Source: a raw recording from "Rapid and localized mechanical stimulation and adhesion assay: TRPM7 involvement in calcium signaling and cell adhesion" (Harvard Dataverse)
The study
The authors vibrate the soft gel beside cultured human umbilical vein endothelial cells (HUVECs) with a glass probe and measure calcium. One series varies the gel coating; the other compares siRNA against the ion channel TRPM7 with non-targeting siRNA.

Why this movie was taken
It is one of many single-field recordings made to compare conditions, not one chosen as an example. The cell received TRPM7 siRNA 2 days earlier and sits on fibronectin-coated 20 kPa polyacrylamide at 37 °C. Left: DIC. Right: same field, YPet/ECFP ratio of the calcium sensor Cameleon (higher = more calcium), log scale: blue ≤1.5, cyan 2.0, green 2.7, yellow 3.7, red ≥5. Brightness follows sensor fluorescence; colour in dim areas is unreliable. Widefield, 40x; pixel size not recorded (about 0.4 µm, inferred). 18 unevenly spaced frames: 0, 30, 60, 90, 120, 225, 233, 243, 253, 263, 273, 283, 293, 303, 333, 363, 393, 423 s. One stimulus falls in the pause between frames 5 and 6 (120-225 s): a probe set about 6 µm from the cell edge, vibrated briefly at about 207 Hz, then lifted. The vibration is not filmed and the probe position is not logged. Fluorescence is smoothed and background-subtracted; no bleach or drift correction.

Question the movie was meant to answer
Does the calcium ratio in a TRPM7 siRNA-treated cell change after the vibration, and if so where, how much and for how long?

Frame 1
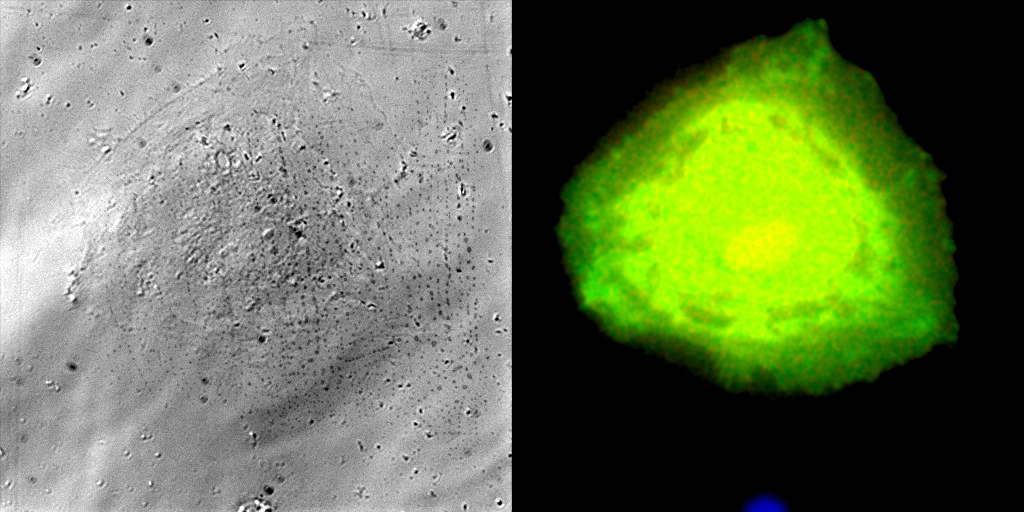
This is a single, widely spread endothelial cell with no visible neighbour touching it, so any calcium change will probably have to come from its own channels and stores. Endothelial cells hold cytosolic calcium low by pumping it out across the plasma membrane and into the ER. Force carried from the matrix through integrins and the actin cytoskeleton can open membrane channels, and ER release through IP3 receptors can amplify the entry. TRPM7, a calcium- and magnesium-permeable channel fused to a kinase, is a candidate for that entry: in human mesenchymal stem cells its siRNA reduced force-induced calcium influx (PMC4337650). Here siRNA should have lowered it, though this recording does not show by how much. The gel vibration will test what response remains.

For now the cell is unstimulated. Cameleon reads about 3.4 through the thick, granular, organelle-rich centre, with no local hot spot or wave front, as expected at rest, though one frame cannot exclude slow oscillations. An oval near the centre reads slightly higher, about 3.6, and is probably the nucleus; that offset may reflect the sensor's surroundings rather than more calcium. The thin surrounding lamella holds little sensor, so its lower, mottled ratio is weak evidence of a real gradient. The ratio is uncalibrated, so this is a baseline for comparison, not a concentration.

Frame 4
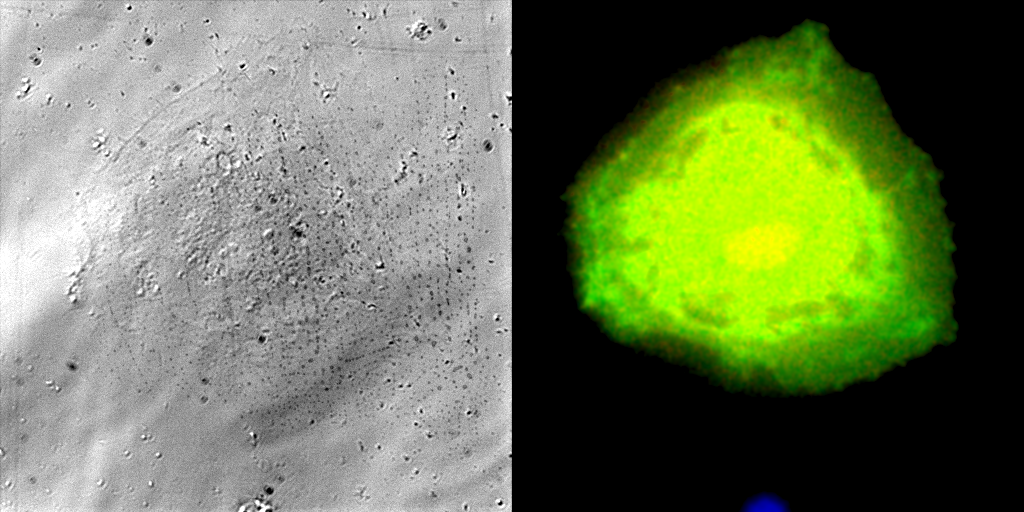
Before any vibration, the cell keeps its calcium close to steady. In this fourth frame (90 s by the recording schedule, despite the 75 s label), Cameleon still reads about 3.4 through the thick centre, and none of the four frames shows a spike, local hot spot or travelling wave. Entry and leak are therefore probably nearly balanced by pumping into the ER and out of the cell, though brief events between frames could be missed. The ratio wavers by only about 1% either way, dipping at 30 s and standing slightly above its start by 90 s, evenly across the centre and probable nucleus. That is too small and too unsteady to call a calcium rise or a bleaching trend, and it sets the scatter against which any later change must be judged.

The margin on the cell's left flank has drawn in step by step, by roughly 5 µm, while the corner just below it stays put. This probably reflects a thin lamella retracting between firmer adhesions, with no accompanying calcium event, although fading sensor signal there could exaggerate it.

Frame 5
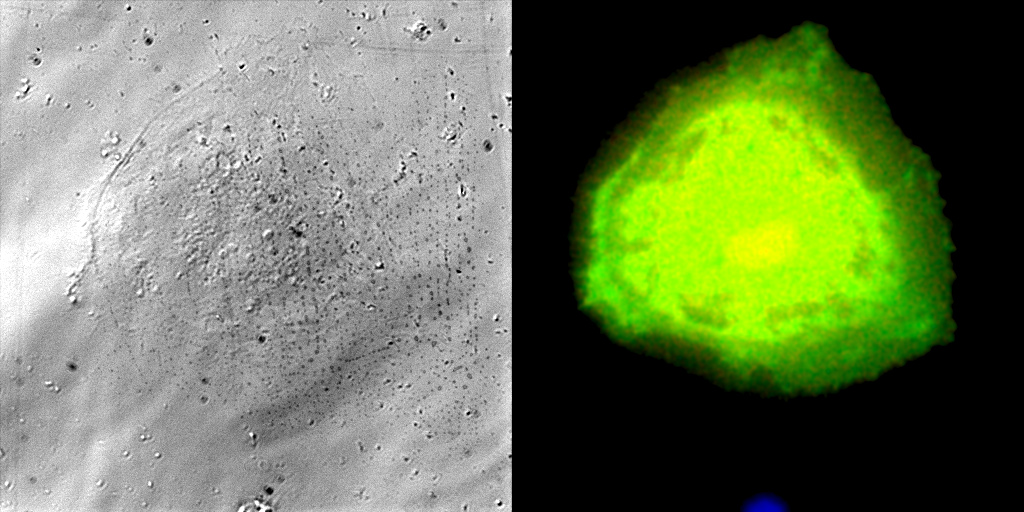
The cell is pulling in its left flank more strongly, still before the vibration (this is the fifth frame, 120 s by the schedule), and calcium does not rise with it. The formerly faint margin becomes a sharp curved ridge in DIC, and particles lying on it shift inward. This supports real retraction, rather than the sensor fading considered earlier. The lower corner holds, probably anchored by firmer adhesions, while actomyosin tension gathers the edge between anchors into a thicker, folded rim. Cameleon brightens along that rim while its ratio stays near 3.1, below the centre's, so more sensor per area fits better than local calcium entry.

The centre and probable nucleus stay within about 1% of their starting ratios, near 3.4 and 3.6, so no bleaching drift has built up over the two minutes before stimulation. Whether TRPM7 loss contributes to the retraction cannot be told from one cell; in another HUVEC study, TRPM7 silencing left cell shape and actin fibre organisation similar to controls (PMC10052067). This ongoing shape change must be separated from any later response to vibration.

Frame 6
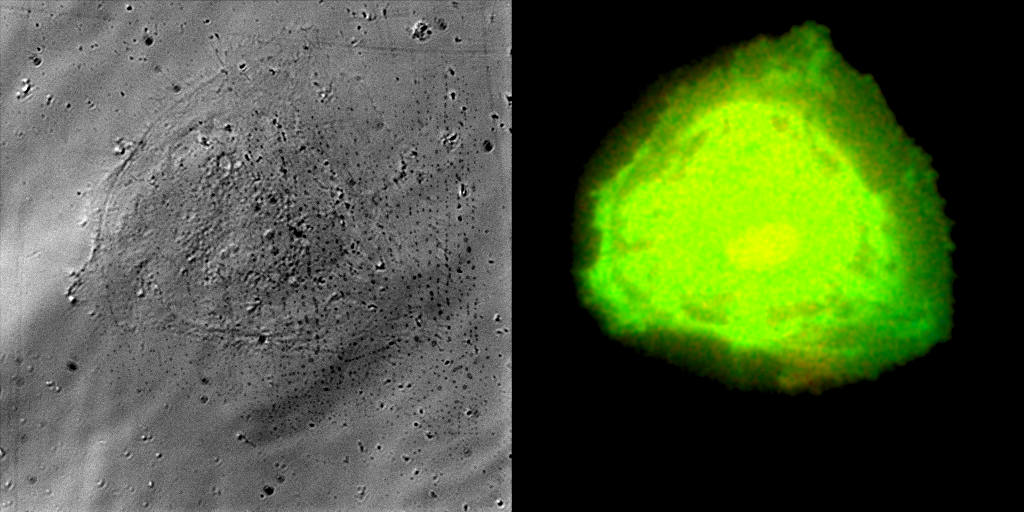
The vibrated cell holds raised calcium at one place, a patch of thin lamella on its lower margin, in this first frame afterwards (the sixth, 225 s by the schedule, despite the 124 s label). Cameleon there is about 17% above rest, 3.6 against 3.0, and the excess falls off inward over about 12-20 µm. Sensor is sparse at the edge, but the rise reaches brighter lamella behind it, and equally dim margin elsewhere does not share it. Local entry through membrane channels, perhaps with nearby store release, is the likely source. Debris that lay outside this margin at 120 s is gone, so the probe probably worked on this side, though its position was not logged. The centre and probable nucleus have not risen. The vibration's exact time in the 105 s pause is unknown, so this may be the tail of a larger transient.

The cell has also changed shape. The lower margin has drawn in by a few micrometres and gathered into a curved ridge in DIC with a sharper sensor-rich rim, and the left flank indents further above its corner, which gives by about 3 µm. Actomyosin is probably pulling thin lamella in between adhesions. Because retraction began earlier, vibration need not have caused it, though it may have added to it.

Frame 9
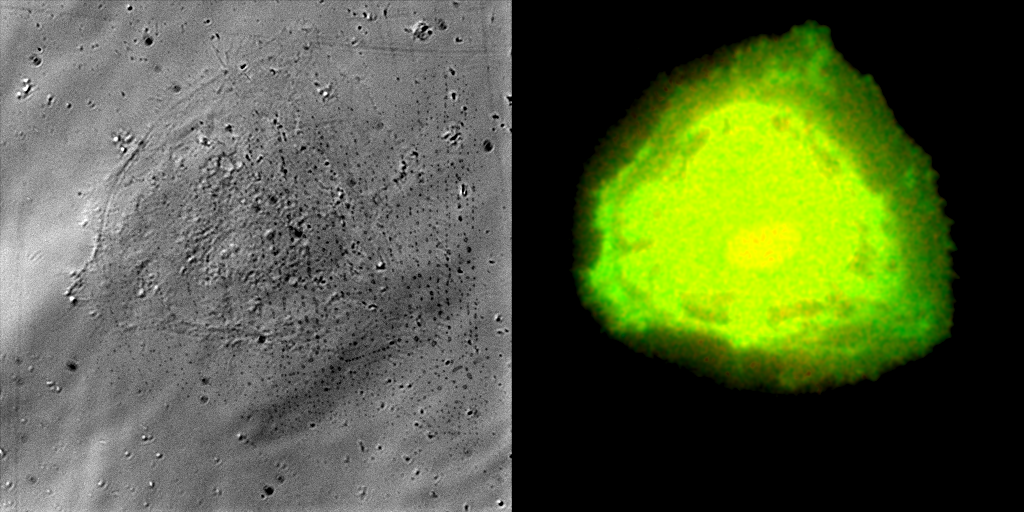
Calcium now appears to spread from the stimulated margin into the rest of the cell over about 28 s (frames six to nine, 225-253 s by the schedule). The lower-margin patch steps down from about 17% to 11-12% above rest and stays there, while the ratio rises behind it. About 16-24 µm inward it climbs from 2% to 6% above rest; at about 40 µm it goes from slightly below rest to 3-4% above; the far side reaches only about 2%. The centre rises by about 4%, from 3.33 to 3.45, and the probable nucleus with it to about 3.7. This graded, edge-led rise over tens of seconds fits diffusion of buffered calcium better than a regenerative IP3-driven wave. Because the patch stays high while the cell average climbs, some entry or store release probably continues, with ions equilibrating through nuclear pores. Uneven fading of the fluorophores could add to the small whole-cell rise, but it cannot readily explain the local lead.

The left and lower margins stop retracting: both rims and the corner hold within about 1 µm, suggesting tension and adhesion are balanced there for now.

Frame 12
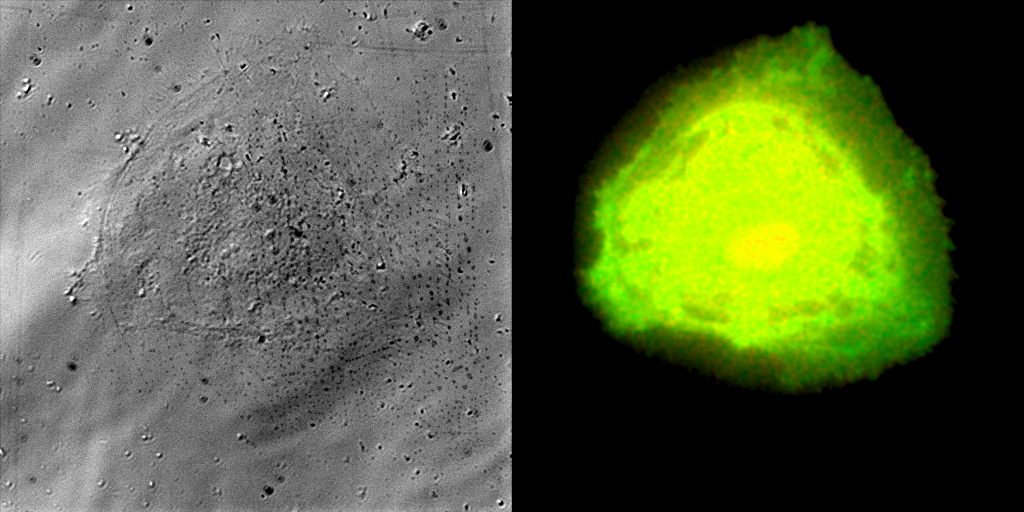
The cell's calcium evens out over these 30 s (frames nine to twelve, 253-283 s by the schedule): the lower-margin patch falls from about 12% to 5% above rest, while the rest of the cell stays on a low plateau. Cameleon stays near 3.5 through the thick centre and 3.7 in the probable nucleus, highest at 263 s and essentially level afterwards. The gradient that led inward from the patch is now shallow. Entry at that margin has probably slowed, letting diffusion and the pumps remove the local excess, while cell-wide entry or store leak and pumping come close to balance. Sensor brightness in the patch hardly changes as its ratio falls, so thinning of the edge does not explain the loss. Steady fading of one fluorophore should have kept pushing the ratio up under the same frequent imaging, so the plateau weakens that explanation without excluding it.

There is still no spike or travelling wave. The rims and anchored corner hold their positions, so tension and adhesion appear to remain balanced. One knockdown cell cannot show whether lost TRPM7 explains the weak response.

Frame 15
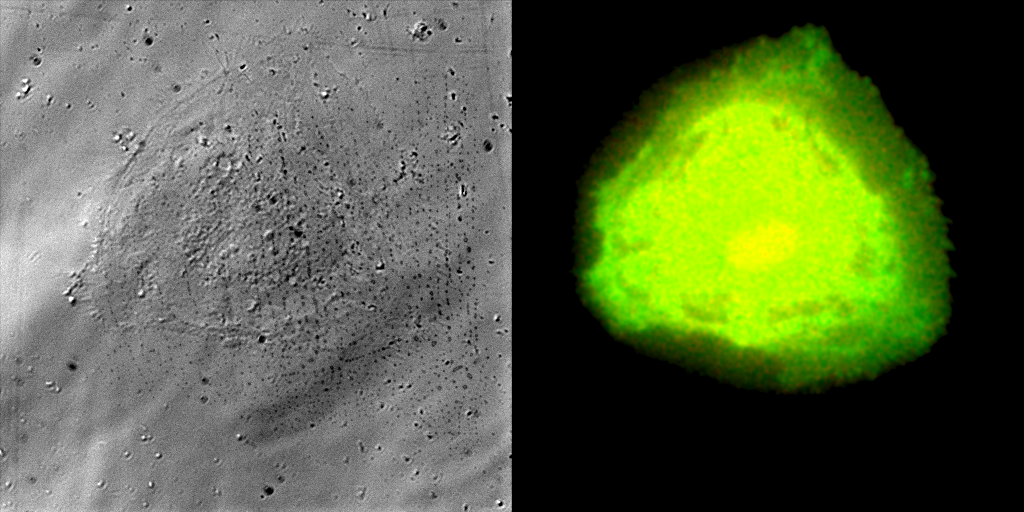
The cell's calcium ratio stays on its plateau and then begins to ease back (frames twelve to fifteen, 283-333 s by the schedule). Cameleon slips by less than 1% through 303 s, then by about 1% more at 333 s, leaving the thick centre near 3.4 and the probable nucleus near 3.6. The dip is shared across the cell, while the lower-margin patch keeps a small excess of about 5% over rest. If the fall is real, pumping into the ER and out of the cell has probably started to outpace a small entry or leak, with the nucleus following by diffusion.

A fall argues against irreversible fading as the sole cause of the earlier rise. Reversible light-driven dimming of one fluorophore could still add to it, because most of the dip comes as imaging slows from every 10 s to every 30 s.

The left ridge softens further in DIC, but marks on the gel stay about as sharp, so a focus shift is not clearly to blame; the folded rim may be flattening. Its edge and the anchored corner stay put, so the margin is not spreading back out. No spike or wave appears.

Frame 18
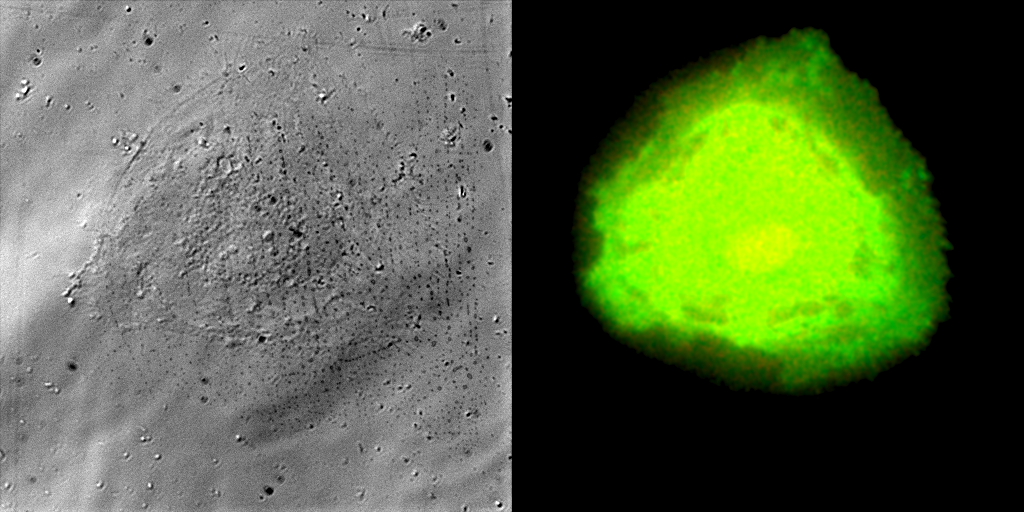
The cell is bringing its calcium ratio back down, slowly and everywhere together, across the last four frames (333-423 s by the schedule). Cameleon falls step by step from 3.4 to 3.3 in the thick centre, ending about 2% below its level before vibration. The probable nucleus falls alongside and keeps its small offset. The lower-margin patch loses its remaining 5% and ends close to its own resting ratio. This steady decline strengthens the earlier reading of recovery. If calcium is falling, SERCA and plasma-membrane pumps are probably clearing a small excess, with nuclear calcium equilibrating through the pores.

The end below baseline may be a slight undershoot or sensor bleaching. Slower imaging could also contribute to this cell-wide fall, so reversible, light-dependent sensor change is not excluded.

The left and lower rims hold their position, but the corner at the other end of the lower margin draws in by about 4 µm and the pointed tip by 1-2 µm. This probably reflects adhesions there giving way, and it happens while the ratio falls, so retraction again proceeds without a calcium rise.

The recording therefore shows a weak response to vibration: a local rise at one margin, then a small, delayed whole-cell change, with no regenerative wave. A larger transient during the pause could have been missed, and TRPM7's role needs control cells.

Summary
This endothelial cell keeps cytosolic calcium low by balancing channel entry and store leak against pumping into the ER and out of the cell. Before vibration (0-120 s), Cameleon held at about 3.4 in the thick centre, within about 1%, with no spike or wave. The left flank was already retracting by 90-120 s, folding into a ridge between firmer anchor points, probably through actomyosin tension. By 225 s, after the stimulus, a second rim had formed along the lower margin, and a patch of lamella there read about 17% above rest while the centre had not risen. Over the next 28-38 s the rise spread inward and the centre and nucleus climbed by about 4%. The patch had fallen to about 5% above rest by 283 s; the centre held near its peak until about 303 s, then eased to about 2% below its starting level by 423 s. Local entry at the stimulated margin, diffusion inward and clearance by pumps would explain this. The left and lower rims persisted throughout, and another corner retracted during the fall, so cell shape did not follow the calcium ratio.

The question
Largely answered for the filmed interval. The ratio changed after vibration, weakly. Where: first at one patch of the lower margin, probably the probe's side, then across the cell. How much: about 17% in the patch (3.0 to 3.6) at 225 s, and 3-4% in the centre and nucleus (3.33-3.37 to 3.47) at 263 s. How long: the patch stayed at 11-12% through 253 s, near 5% from 283 to 333 s, and reached baseline by about 393 s; the centre was raised from about 243 to 333 s. Thin lamella is dim, but equally dim margin elsewhere shows no such patch. Light-dependent sensor change could add to the small whole-cell part, but not readily to the patch. A non-targeting control filmed the same day on nearly the same schedule rose about 8% and fell back while still imaged every 10 s, which also argues against an imaging-rate effect. A larger transient between 120 and 225 s could be missed. TRPM7's role cannot be read from this cell: in human mesenchymal stem cells TRPM7 siRNA reduced force-induced calcium influx (PMC4337650), but other TRPM7 siRNA cells in this collection more than doubled their ratio.

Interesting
1. The calcium rise was local and led from the edge. Two other recordings of TRPM7 siRNA cells also show the signal strongest toward the lower margin in the first frame after a stimulus, supporting entry beside the probe. The patch is clear; the channel is unknown. Test by logging probe position, filming through the stimulus, removing external calcium, and blocking Piezo1, TRPV4 or IP3 receptors.

2. The left flank retracted before stimulation without a calcium rise, and particles on its edge moved inward with it. This may be calcium-independent contraction, for example Rho-kinase-driven. The lower rim formed across the pause, where debris beyond that margin also vanished by 225 s, so the probe may have helped detach lamella there. Retraction is fairly certain; mechanism is a guess. Test with ROCK or myosin inhibitors, traction force imaging, control siRNA, and sham-lowering the probe.

3. The probable nucleus read about 6% higher than cytoplasm throughout, and both changed together. Stable offset suggests different sensor surroundings; shared kinetics fit calcium equilibrating through pores, or a common optical artefact. The resting ratio, about 3.4, is also above the 1.8-2.4 of five other cells opened from this collection, from raised calcium or a difference in sensor or imaging. Test with a nuclear stain, in-cell calibration, and a calcium-insensitive Cameleon under identical illumination.

